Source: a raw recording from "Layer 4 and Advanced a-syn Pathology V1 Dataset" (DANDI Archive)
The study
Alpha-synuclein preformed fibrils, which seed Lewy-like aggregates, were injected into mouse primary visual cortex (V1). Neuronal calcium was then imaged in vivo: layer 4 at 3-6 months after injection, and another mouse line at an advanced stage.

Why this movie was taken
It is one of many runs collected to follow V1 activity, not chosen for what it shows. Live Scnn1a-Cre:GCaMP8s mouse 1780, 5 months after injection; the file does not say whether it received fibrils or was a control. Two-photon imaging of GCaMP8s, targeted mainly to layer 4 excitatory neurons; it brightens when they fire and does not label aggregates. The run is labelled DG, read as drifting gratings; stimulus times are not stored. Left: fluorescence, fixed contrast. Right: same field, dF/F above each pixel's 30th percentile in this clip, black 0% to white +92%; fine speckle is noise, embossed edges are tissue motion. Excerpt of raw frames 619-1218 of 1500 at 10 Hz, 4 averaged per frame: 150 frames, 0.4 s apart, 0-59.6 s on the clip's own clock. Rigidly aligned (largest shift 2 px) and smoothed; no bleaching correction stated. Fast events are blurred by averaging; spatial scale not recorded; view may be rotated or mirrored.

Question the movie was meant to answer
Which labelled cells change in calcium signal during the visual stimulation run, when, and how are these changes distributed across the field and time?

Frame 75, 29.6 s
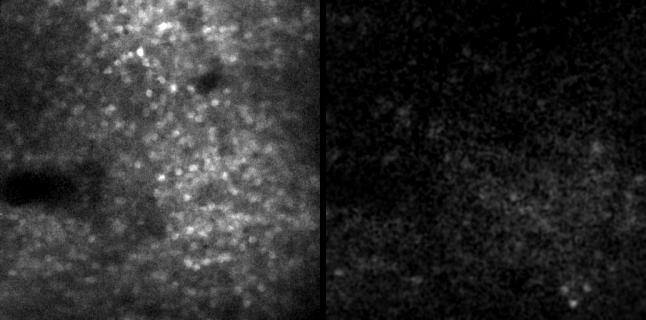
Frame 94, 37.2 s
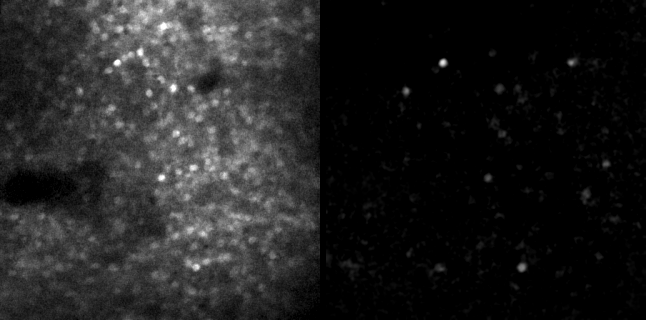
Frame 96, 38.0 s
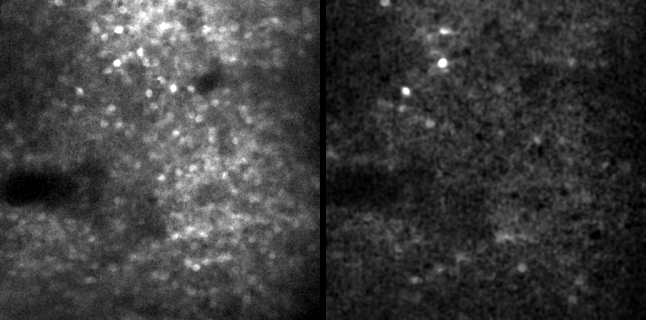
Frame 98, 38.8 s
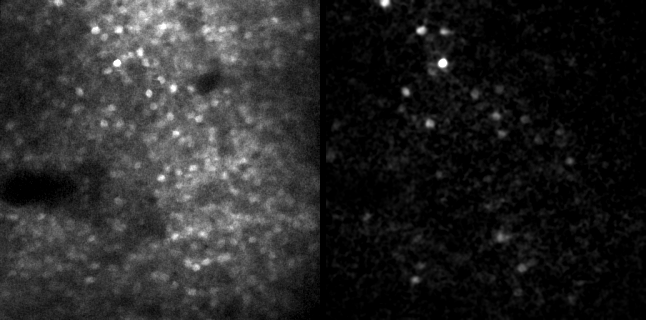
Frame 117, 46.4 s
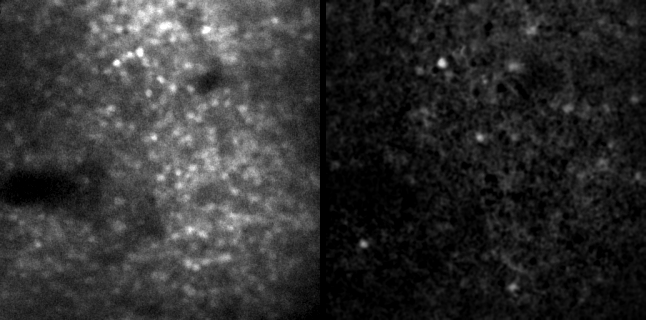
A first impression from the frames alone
One neuron holds a plateau of about 13 s across several recruitment cycles. Seen: the soma is active at 32.0 s in a nearly silent field, before the wave at 33.6 s. It is near or at the display ceiling from 34.4 s to about 45.2 s, while broad waves rise and collapse around it, and fades by 47.6 s. Known: GCaMP8s loses much of its signal within a second of spiking, so slow decay alone cannot explain this. Inference: continued firing or calcium entry that ignores the 4 s cycle. Candidates are an arousal-linked state, broad tuning to successive gratings, abnormal excitability, or a calcium plateau in a stressed cell. Clipping hides any 4 s modulation on top.

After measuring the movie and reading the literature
One brain cell stayed active about fifteen seconds
In a mouse's visual cortex one nerve cell stayed bright for about 15 seconds, with dips that the clipped display hides; only 2 of 337 active cells counted in six movies stayed bright for 14 seconds or more, and the cause cannot be told from these files.

What would settle the cause cannot be tested here: stimulus times, behaviour, injection status and the unclipped 1500-frame trace are absent. The available test of whether the cell shares the field's rhythm was not significant (r 0.34, null 0.06).

The event itself is real. One soma in the upper chain jumps within one 0.4 s frame at 32.0 s, when the next largest rise among candidate cells is a quarter as big, and stays above 35% dF/F for 15.6 s. Five nearby chain somata stay flat or fall, image sharpness is unchanged and no frames repeat. One soma further off, (149,92), does rise.

How rare is it? Of 337 active cells in six movies, 2 reach 14 s, 6 reach 12 s and 18 reach 8 s. In this movie no other cell of 80 reaches 12 s. Shorter long runs are ordinary in this set; one of this length is not common. At each cell's half peak, its run is 12.8 s and the counts are 1, 3 and 23.

Is it a plateau? Clipping flattened the top. My flank traces suggested five or more bursts with deep dips, but opposite sides of the soma disagreed, because the soma moves by up to about 1 px. A fit that allows movement and treats clipped pixels as censored still shows variation well beyond a simulated flat event: down to about half of peak near 36-37.6 s, and briefly at 43.2-43.6 s. Axial movement may add to these dips. So activity is sustained and graded, neither flat nor a train of separate 4 s pulses, which a simple model would dip to about 20%.

Could processing have made it? Clipping made the flat look. Averaging four frames (0.4 s) cannot join events seconds apart, but hides faster bursts. The 30th-percentile baseline comes from this clip, so size depends on the excerpt. The excerpt, 600 of 1500 frames, hides recurrence. Rigid alignment leaves local movement.

Best reading (about 0.65, inferred): a responsive layer 4 neuron firing through a sustained drive, with decay smoothing the gaps. Firing unrelated to the gratings (0.2) overlaps and cannot be separated; the early onset and low 4 s power favour it. A fibril effect (0.07) has no specific support and no test.

The record does not discuss it and no source paper was found. Nearest opened work: 20-30 s cortical transients after dopamine-area stimulation, and fibril-seeded S1 with larger, more frequent transients but unchanged decay. What is left is a single uncontrolled example, scored low.

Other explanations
1. Firing independent of the gratings (internal or state-linked only): about 0.2. For: onset in a quiet field, low 4 s power, no clear population lock. Against: no behaviour trace; only one such event in 60 s. Overlaps the best explanation and cannot be separated.
2. Fibril-related hyperexcitability or calcium plateau: about 0.07. For: longest run in this field, rare in the set. Against: nothing specific; fast onset, graded amplitude, return towards baseline, quiet brightness within the range of neighbours. Injection status unknown, aggregate staining absent, so untested.
3. Mislabelled interneuron or other cell type: about 0.03. Untested.
4. Slow axial movement or display artefact making the whole event: about 0.03. Against: one soma, one-frame onset, five chain somata flat or lower, sharpness unchanged. For: the residual correlates with sharpness (r 0.47) and neuropil (0.33) (flank trace), so some axial contribution to the dips is not excluded.
5. Decay after a single burst: about 0.02. Against: amplitude rises again by far more than fit noise (182 to 348); published jGCaMP8s V1 half-decay maximum 0.67 (units not shown, presumably seconds). Decay here looks slower than that, so events in this field may include continued firing.

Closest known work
PMC4206826 (opened at find-words): nearest for duration. Same: awake mouse cortex, two-photon, neuronal Ca2+ transients of 20-30 s. Different: prefrontal layer 2/3, population response to high-frequency VTA stimulation, slow rise over 6-7 s; stimulating lateral visual cortex gave only transients decaying in about 5 s.
PMC8643497 (opened): nearest for disease model. Same: fibril-seeded cortex, in vivo; transients more frequent and larger. Different: S1 layer 2/3, GCaMP6s, striatal seeding, 9 months; isolated-transient kinetics unchanged; no such plateau in passages read.
PMC10060165 (opened): jGCaMP8 in V1; decay statistics.
PMC5030095 (opened): locomotion modulation of V1, including 331 layer 4 excitatory cells; a candidate mechanism, no 15 s event in passages read.
PMC8376248 (opened): V1 ensembles with 2 s gratings; indirect.
Left as new: one uncontrolled example, in layer 4 V1 with GCaMP8s, of a long spontaneous-or-evoked event.

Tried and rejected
- My first reading, a run of merged bursts peaking at 35, 38-39, 40, 41.6 and 44 s: narrowed. Opposite soma sides disagree; the motion-corrected fit keeps dips at about 36-37.6 and 43.2-43.6 s only.
- My first statement of zero local shift: that crop did not contain this soma. The fitted centre moves up to about 1 px.
- Spatial cluster of co-active cells: rho -0.03, p 0.77; near-cell null p 0.27.
- Partner cells chosen by correlation gave r 0.45 above every shift: circular, not claimed.
- Locking to 4 s: not supported, on a contaminated trace.
- Nuclear filling: centre-bright, as are measured neighbours; uninformative.
- Core extrapolations gave different peaks: 0.75 dF/F (fit r 0.57) and 1.1 (r 0.82). Peak size is uncertain.
- The Gaussian shape was fitted on four early event frames over a coarse grid; residual amplitude may be biased, though checkerboard halves agree (r 0.93), which tests pixel noise only.
- First survey script failed on a format error, rerun as checks.

